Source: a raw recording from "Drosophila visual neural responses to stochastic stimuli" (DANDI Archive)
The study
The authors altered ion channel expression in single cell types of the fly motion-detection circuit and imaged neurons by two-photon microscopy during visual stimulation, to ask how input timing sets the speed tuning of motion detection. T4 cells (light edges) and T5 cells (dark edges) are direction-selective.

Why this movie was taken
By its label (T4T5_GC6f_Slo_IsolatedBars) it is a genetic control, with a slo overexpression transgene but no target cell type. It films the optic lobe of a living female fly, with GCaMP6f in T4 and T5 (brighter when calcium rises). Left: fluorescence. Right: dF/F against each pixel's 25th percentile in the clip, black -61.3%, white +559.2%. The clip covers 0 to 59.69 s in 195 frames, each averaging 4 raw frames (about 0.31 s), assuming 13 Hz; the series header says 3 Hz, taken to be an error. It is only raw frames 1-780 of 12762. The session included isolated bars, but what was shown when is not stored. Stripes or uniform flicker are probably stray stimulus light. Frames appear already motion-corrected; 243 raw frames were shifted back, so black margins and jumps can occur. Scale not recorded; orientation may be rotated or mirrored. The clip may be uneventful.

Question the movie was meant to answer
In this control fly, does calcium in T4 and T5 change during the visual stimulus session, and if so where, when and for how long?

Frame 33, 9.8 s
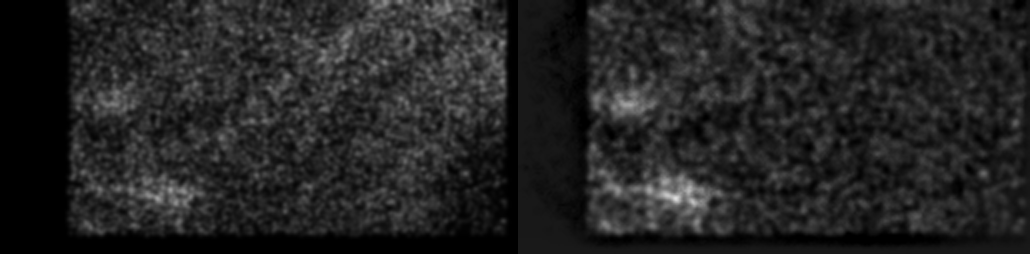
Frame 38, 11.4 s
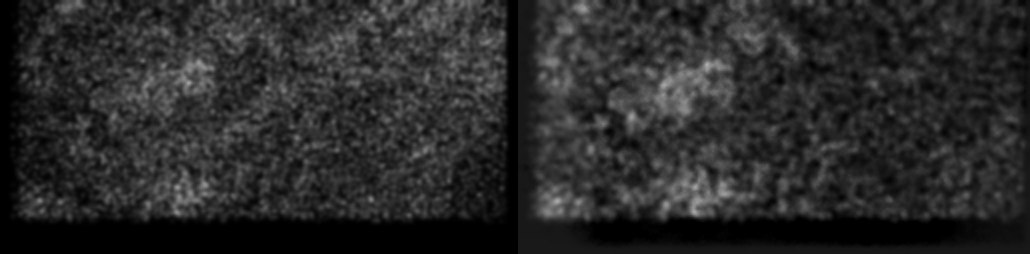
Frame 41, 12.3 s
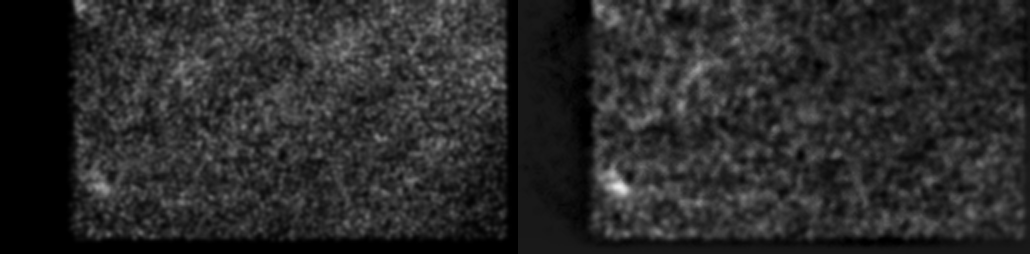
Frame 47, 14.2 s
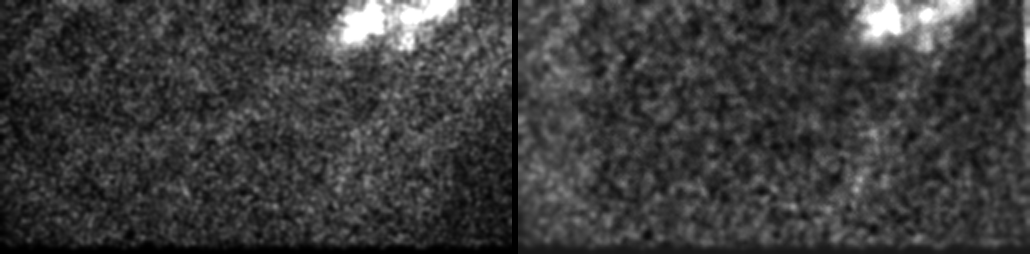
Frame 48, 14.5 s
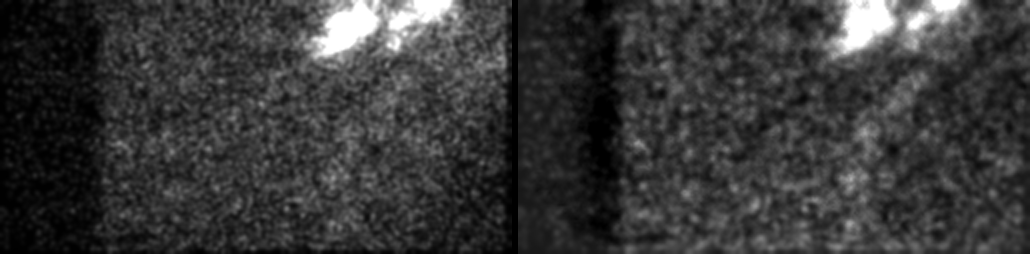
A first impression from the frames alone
Light steps alternate about every 12 s in a four-step, roughly 49 s cycle, as a moving light/dark edge protocol would. Seen: the even veil starts rising near 8 s, falling near 20 s, rising near 32 s, falling near 45 s and rising again near 57 s. The spacing is nearly equal, and nearly all strong local calcium rises fall within or just after these ramps. The site pattern of the first ramp returns on the fifth. Inference: gradual ramps with local responses scattered through them fit light and dark edges sweeping the screen in turn, then repeating. This looks more like an edge-based mapping stimulus at the start of the session than the isolated bars in the label. If so, the polarity and order of the stimuli can be partly recovered from the movie although they were not stored. Unexplained: the ramps differ in length (the 32-35 s rise is shorter than the others), so the sweeps may differ in direction or speed.

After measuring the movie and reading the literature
Stray light reveals a probable sweeping-edge stimulus
Stray screen light in the film rises and falls every 12 seconds, and in four of six flies the motion-sensing cells light up in a wave that goes one way and then the other, as if light and dark edges swept across the screen.

Three decisive tests could not be run: the stimulus log, the raw frames beyond one minute, and a movie with a different stimulus. What follows is therefore a reconstruction.

The first reader saw an even glow that brightens and dims about every 12 s and proposed sweeping light and dark edges. The glow is real and is not calcium. In the unlabelled corner it switches between about 19 and 53 raw units, against noise near 1.6, and returns to the same floor. Each change is a ramp of about 4-5 s followed by a hold. All five other flies show local responses on this schedule, and four show the glow. Three labelled genotypes share it, so it belongs to the apparatus. Stray stimulus light is a known contaminant.

The calcium suggests that the ramps come from something moving. In the main fly, peaks travel left to right in the first rise and fall (rank correlation with position +0.72, +0.80), then right to left in the second pair (-0.74, -0.75). No time shift of the data reproduced this (0 of 60). Four of six flies show this reversal with intervals excluding zero; two do not. T4 and T5 are arranged as a map of visual space (established knowledge), so a moving edge is the natural cause.

Several results limit this. At identical sites the first and third transitions are strongly opposed only in the main fly, and near zero in the other five. Without motion-shifted frames the main fly's third transition loses its gradient (-0.06), while the others keep theirs. Orthogonal directions remain possible. A veil time-reversal test was weak.

The 49 s cycle cannot be read from the light, which repeats at half that period. The last second of local activity best matches the moment 49 s earlier in four of six flies, the main one included. One other slightly prefers 24.6 s, and one matches neither well. Only about 2.5 s of the repeat is visible.

Two details of the reader fail: the third ramp is not shorter in the corner, and 'nearly all' is too strong, with 69% of activity in ramps that fill 48% of the time (p = 0.13).

Processing could not have made the main result. Averaging four raw frames blurs timing to 0.31 s, far below the ramps; I used the fluorescence panel, so the dF/F baseline plays no part; motion shifts affect one transition as stated. The one-minute excerpt is what leaves the cycle unproven.

The ordinary explanation is a mapping routine before the main stimulus. Another laboratory always starts T4/T5 recordings with such edges. The source paper was unreadable. Edge identity, T4/T5 assignment and purpose are inferred. The value is practical; the biology is known.

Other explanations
1. Whole-screen fades with no motion. For: the corner veil alone would look the same, and two of six flies show no clean reversal. Against: four of six show a wave that reverses. About 0.06.
2. Very wide bars, with leading and trailing edges as the two steps. For: a screen-wide bar with a 6 s hold gives nearly the same light and wave. Against narrow isolated bars: the veil stays bright for about 6 s. About 0.06.
3. Edges in orthogonal, not opposite, directions (for example one pair horizontal, one vertical). For: same-site latencies of rise 1 and rise 3 are near zero in five of six flies. Against: fall 2 vs rise 3 is negative in five of six, and the x-gradients reverse in four of six. About 0.10; this changes only the directions.
4. Focus drift, bleaching or brain motion. Against: unlabelled tissue rises equally, returns to its floor (19, 18, 19) and keeps the same timing in different flies. For: 243 raw frames were shifted in the main movie, and its third transition loses its gradient without them. Under 0.01 for the veil; it cannot explain the waves in rec_15983049, where no frame was dropped by the filter.
5. Calcium or neuropil glow. Against: the unlabelled corner changes about 2.8-fold and holds while cells are quiet. About 0.02 as the sole cause; dim-pixel traces in other flies do contain calcium bumps.
6. Unequal ramps mean different speeds. Main-corner 10-90% durations are 4.7, 4.9, 4.8 and 3.9 s, so it is not needed, though the fourth is shorter. The reversal fit favours opposite direction for rise 1 vs rise 3 (0.070 vs 0.112) but is undecided for others.

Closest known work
Nearest that I opened: PMC13211874, another laboratory. It states that T4/T5 recordings always started with ON and OFF edges moving in four directions, at 20 deg/s, to pick regions automatically. Same: edge mapping at the start of T4/T5 imaging. Different: stated there, not recovered from stray light; four directions, whereas I see at most two. What is left as new: only the reconstruction of this dataset's unstored schedule.
PMC7515906 (opened): stimulus light in the detection range causes an artefact in two-photon fly images. Same cause of the veil; not used for timing.
PMC5047565 (opened): suggests a retinotopic layout of T4/T5 axons; no such sequence in the passages read.
PMC9041195 (found, not opened): interleaving stimulus light and detection to avoid crosstalk.
PMC5582866 (found, abstract only): T4 responds to ON and T5 to OFF motion.
PMC9474608: source paper, could not be opened.

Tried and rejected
Time-reversal of veil ramps: favours reversal for rise 1 vs rise 3 and fall 2 vs rise 3 in both flies tested, undecided elsewhere, so treated as weak. Low-threshold latency maps were contaminated by veil gradients in the main movie, where transition 3 gave -0.09 and 4 gave -0.36; local thresholds of 15, 20 and 30 display units, in a version that also excludes edge tiles with many missing frames, agree with one another. The first latency correlations between transitions, with no prominence filter, were mostly near zero. Veil lag fitting did not separate 24.6 s from 49 s. Dropping shifted frames removed the gradient of the main movie's third transition. Guessed paper ids were unavailable or unrelated. Raw frames beyond 780 are unavailable.

